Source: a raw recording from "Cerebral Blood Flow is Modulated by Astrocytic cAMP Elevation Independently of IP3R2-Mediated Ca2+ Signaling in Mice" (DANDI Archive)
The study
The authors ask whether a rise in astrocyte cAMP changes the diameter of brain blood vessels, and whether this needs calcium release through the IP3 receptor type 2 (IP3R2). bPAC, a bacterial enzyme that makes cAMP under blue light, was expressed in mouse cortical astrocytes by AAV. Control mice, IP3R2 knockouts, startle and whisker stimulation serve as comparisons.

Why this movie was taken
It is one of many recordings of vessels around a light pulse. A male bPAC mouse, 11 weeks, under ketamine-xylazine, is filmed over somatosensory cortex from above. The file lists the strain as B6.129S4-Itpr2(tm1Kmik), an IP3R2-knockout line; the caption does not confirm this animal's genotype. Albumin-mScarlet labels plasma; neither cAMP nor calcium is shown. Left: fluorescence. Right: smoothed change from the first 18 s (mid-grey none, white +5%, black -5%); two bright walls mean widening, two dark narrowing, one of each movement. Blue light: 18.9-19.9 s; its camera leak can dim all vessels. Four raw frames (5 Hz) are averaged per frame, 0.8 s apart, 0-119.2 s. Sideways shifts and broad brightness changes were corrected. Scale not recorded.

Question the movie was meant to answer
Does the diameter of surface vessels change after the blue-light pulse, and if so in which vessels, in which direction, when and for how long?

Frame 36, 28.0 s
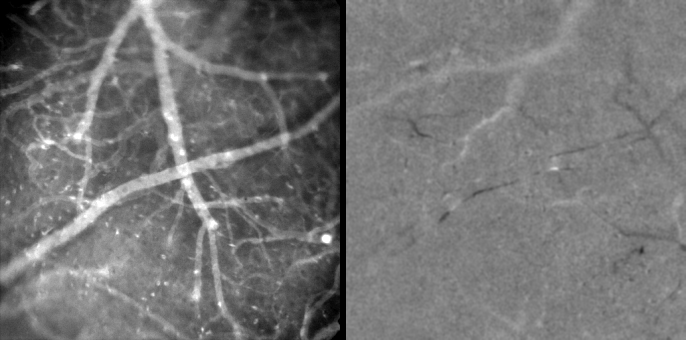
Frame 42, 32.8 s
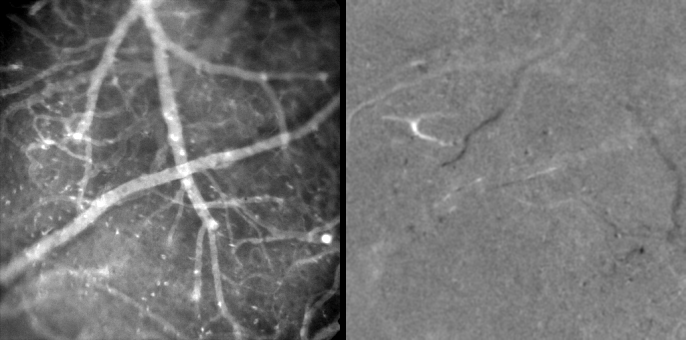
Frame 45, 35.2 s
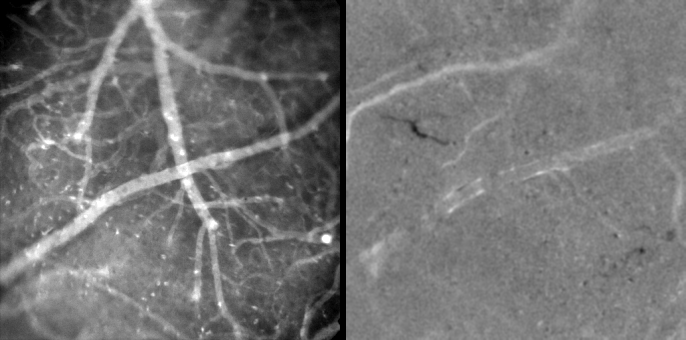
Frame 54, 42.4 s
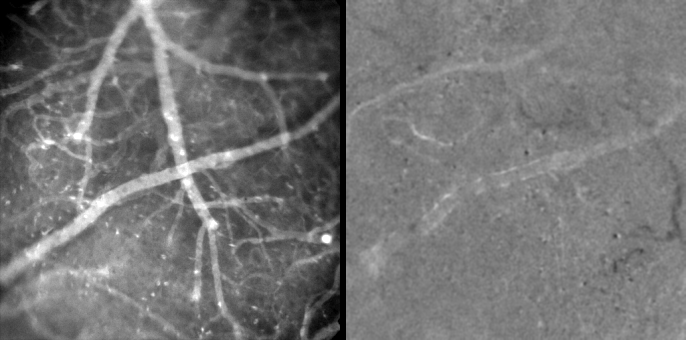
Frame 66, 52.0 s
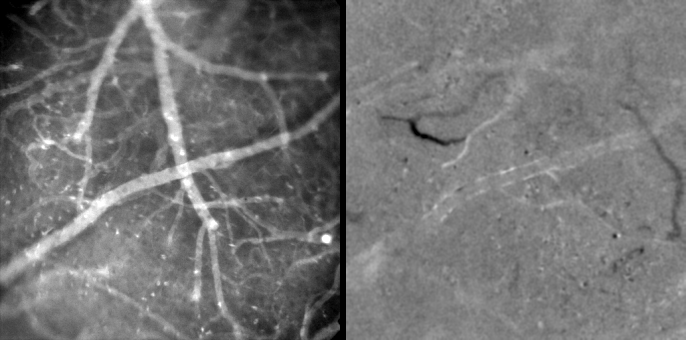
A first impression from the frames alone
A slow dip, widening and deeper narrowing that has not recovered 99 s after a 1 s pulse. Seen: about 2.5% narrower near 29 s, 2-3% wider from about 34 to 60 s, then narrower from about 73 s, reaching 5-6% with paired dark margins to the end. Swings before light are about 1%, and the tree's upper trunk stays nearly constant. The late narrowing is larger and longer than the widening, so a simple transient dilation does not describe it. Inference: the dilation may be followed by an active constrictor phase, such as raised tone after loss of a dilator or a second astrocyte signal. Slow vasomotion under ketamine-xylazine or vessel-specific focus drift remains possible. The notes' second recording of this mouse had the same order at smaller size, which favours a light-linked sequence.

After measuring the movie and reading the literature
Brain artery narrows slowly after brief light pulse
In one anaesthetised mouse, a probable surface brain artery narrowed by about 5% late in both of two recordings that included a brief blue-light pulse, after a short widening; the narrowing is real, but no recording without light was available, so its cause is unknown.

No recording of this vessel without light is available, so the cause of what follows is untested. One available test, alignment of the two recordings, did not support a light-locked response.

The calibre change itself is real. In one probable artery of one mouse, wall fits along eleven usable segments show a dip to -2.5% at 29.6 s, a widening averaging 2.1% from 34 to 59 s, then narrowing to -4.9% on average over the last 23 s. A model-free measure agrees at slightly smaller size (-4.4%). All eleven segments narrow, both walls move inward, and the trunk beneath changes by only 0.7%. Simulated defocus and brightness changes do not reproduce it. This indicates a change in vessel diameter, not optics; that muscle tone produced it, and that the vessel is an artery, are inferences.

The dip is probably ordinary vasomotion. Before the pulse the vessel already swung by 1.1-1.6% each way, and the dip falls at about the next trough of that rhythm. The widening exceeds the short baseline and may be evoked by light, either through astrocyte cAMP or directly: blue light alone dilates arterioles under ketamine-xylazine.

The late narrowing appears in two of two recordings of this vessel. In the second, after 200 ms of light, it reaches -4.7% at 80-95 s, but the widening lasts about 8 s instead of 30 s, and the traces do not align beyond chance. That recording starts 6% below the first one's baseline, which suggests wandering tone, although neighbours start 1-3.5% lower and the recording order is unknown.

Other animals are mixed. In bPAC subject 186, no stretch of the responding artery narrows (+3 to +11% at the end). In 189, one vessel widens and later narrows by 2-4%, but its brightness changes greatly, and the four others do not narrow. Nine well-fitted control vessels stay within 1% at the end, yet none is a clearly active artery, so they are weak controls.

Slow spontaneous or anaesthetic change in tone is my preferred reading (about 60%); a light-linked constrictor phase remains possible (about 20%). Stationary noise fitted to the baseline does not reach the late level, but a random walk does in about one run in five. The excerpt leaves out 46 s before and 154 s after the clip, exactly what would help.

The nearest opened paper reports flow rising and then falling below baseline, also in IP3R2 knockouts, with another stimulus. The source paper could not be read. What is left is one vessel's long narrowing, worth checking in the unused raw frames and in no-light recordings.

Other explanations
1. Light-linked dilation then an active constrictor phase: about 0.2. For: order in 2 of 2 recordings of this vessel; 1 ambiguous vessel in 189. Against: 0 of 4 stretches in 186; widening about 30 s versus 8 s; rise offset by 3-5 s; neither cAMP nor calcium imaged. Untested.
2. Passive undershoot, or a systemic change (blood pressure, CO2, anaesthetic depth): about 0.15. For: both recordings narrow. Against or unknown: physiology not recorded; a systemic cause need not be light-linked, so it overlaps with the best explanation.
3. Direct blue-light dilation of smooth muscle, known under ketamine-xylazine: may add to the widening (not exclusive) but does not by itself predict late narrowing. The control mice do not exclude it, because no control vessel is clearly an active artery (rhythmic RMS 0.12-0.45% versus 0.77-0.85% here).
4. Focus, motion, bleaching or processing artefact: under 0.05.

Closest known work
Nearest opened paper: PMC3681769. Basal-forebrain stimulation gives a blood-flow rise and then a fall below baseline, in wild type and IP3R2 knockouts. Same: order up then below baseline. Differs: electrical cholinergic stimulus, urethane, laser Doppler flow.
- PMC10487464 (opened): nearest method. Albumin-mScarlet vessels through thinned skull with blue light in astrocyte Opto-alpha1AR mice. Mean diameter and variability did not differ before versus after repeated stimulation. Differs: Gq not cAMP, awake; no late constriction in the passages read.
- PMC5290324 (opened): blue light alone dilates arterioles under ketamine-xylazine, not isoflurane. Differs: no late narrowing in the passages read.
- PMC4468581 (opened): ChR2 astrocytes, fast flow rise (onset about 0.7 s). Differs: flow, faster; no later fall in the passages read.
- PMC10942987 (opened): arteriolar vasomotion 0.13-0.15 Hz, 2.8-4.9%. Same: size of the short swings; here slower (14-18 s). Differs: no minute-long narrowing in the passages read.
- PMC12017770 (not opened): pyramidal-cell vasoconstriction.
Left as new: only a below-baseline narrowing of at least 40 s in one vessel after an astrocyte-bPAC pulse, cause untested.

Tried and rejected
- Defocus, sideways motion, gain, offset, brightness gradient, clipping: none reproduces the narrowing.
- Averaging and excerpting: four raw frames (0.8 s) per frame can hide or alias heartbeat and breathing. This might distort the short swings, though long exposures would smooth the heartbeat (inference); aliasing is unlikely to give a sustained one-way narrowing. Raw rate was not available to test. Baseline is the first 18 s of the clip, which excludes 46 s of earlier raw frames and 154 s of later ones (raw frames 231-830 of 1600); a slow trend or recovery would be missed, and the excerpt could make a wandering tone look like a response.
- Time-locking between the two recordings: not supported, low power.
- Noise model: depends on the assumed drift.
- 189 'right' vessel: found to narrow late, but brightness swings make its width unreliable. 189 'top' (+6.0%) has a brightness change of -24% and is likewise weak.
- Control mouse 158, 'small' and 'rt': noisy (baseline SD 2.3-2.8%), 'small' reads -2.4% at the end; not used as evidence.
- Also against a clean within-movie reference: in 145 the trunk drifts by -1.5%, and there segments of the oblique vessel vary from 0 to -7% at the end.

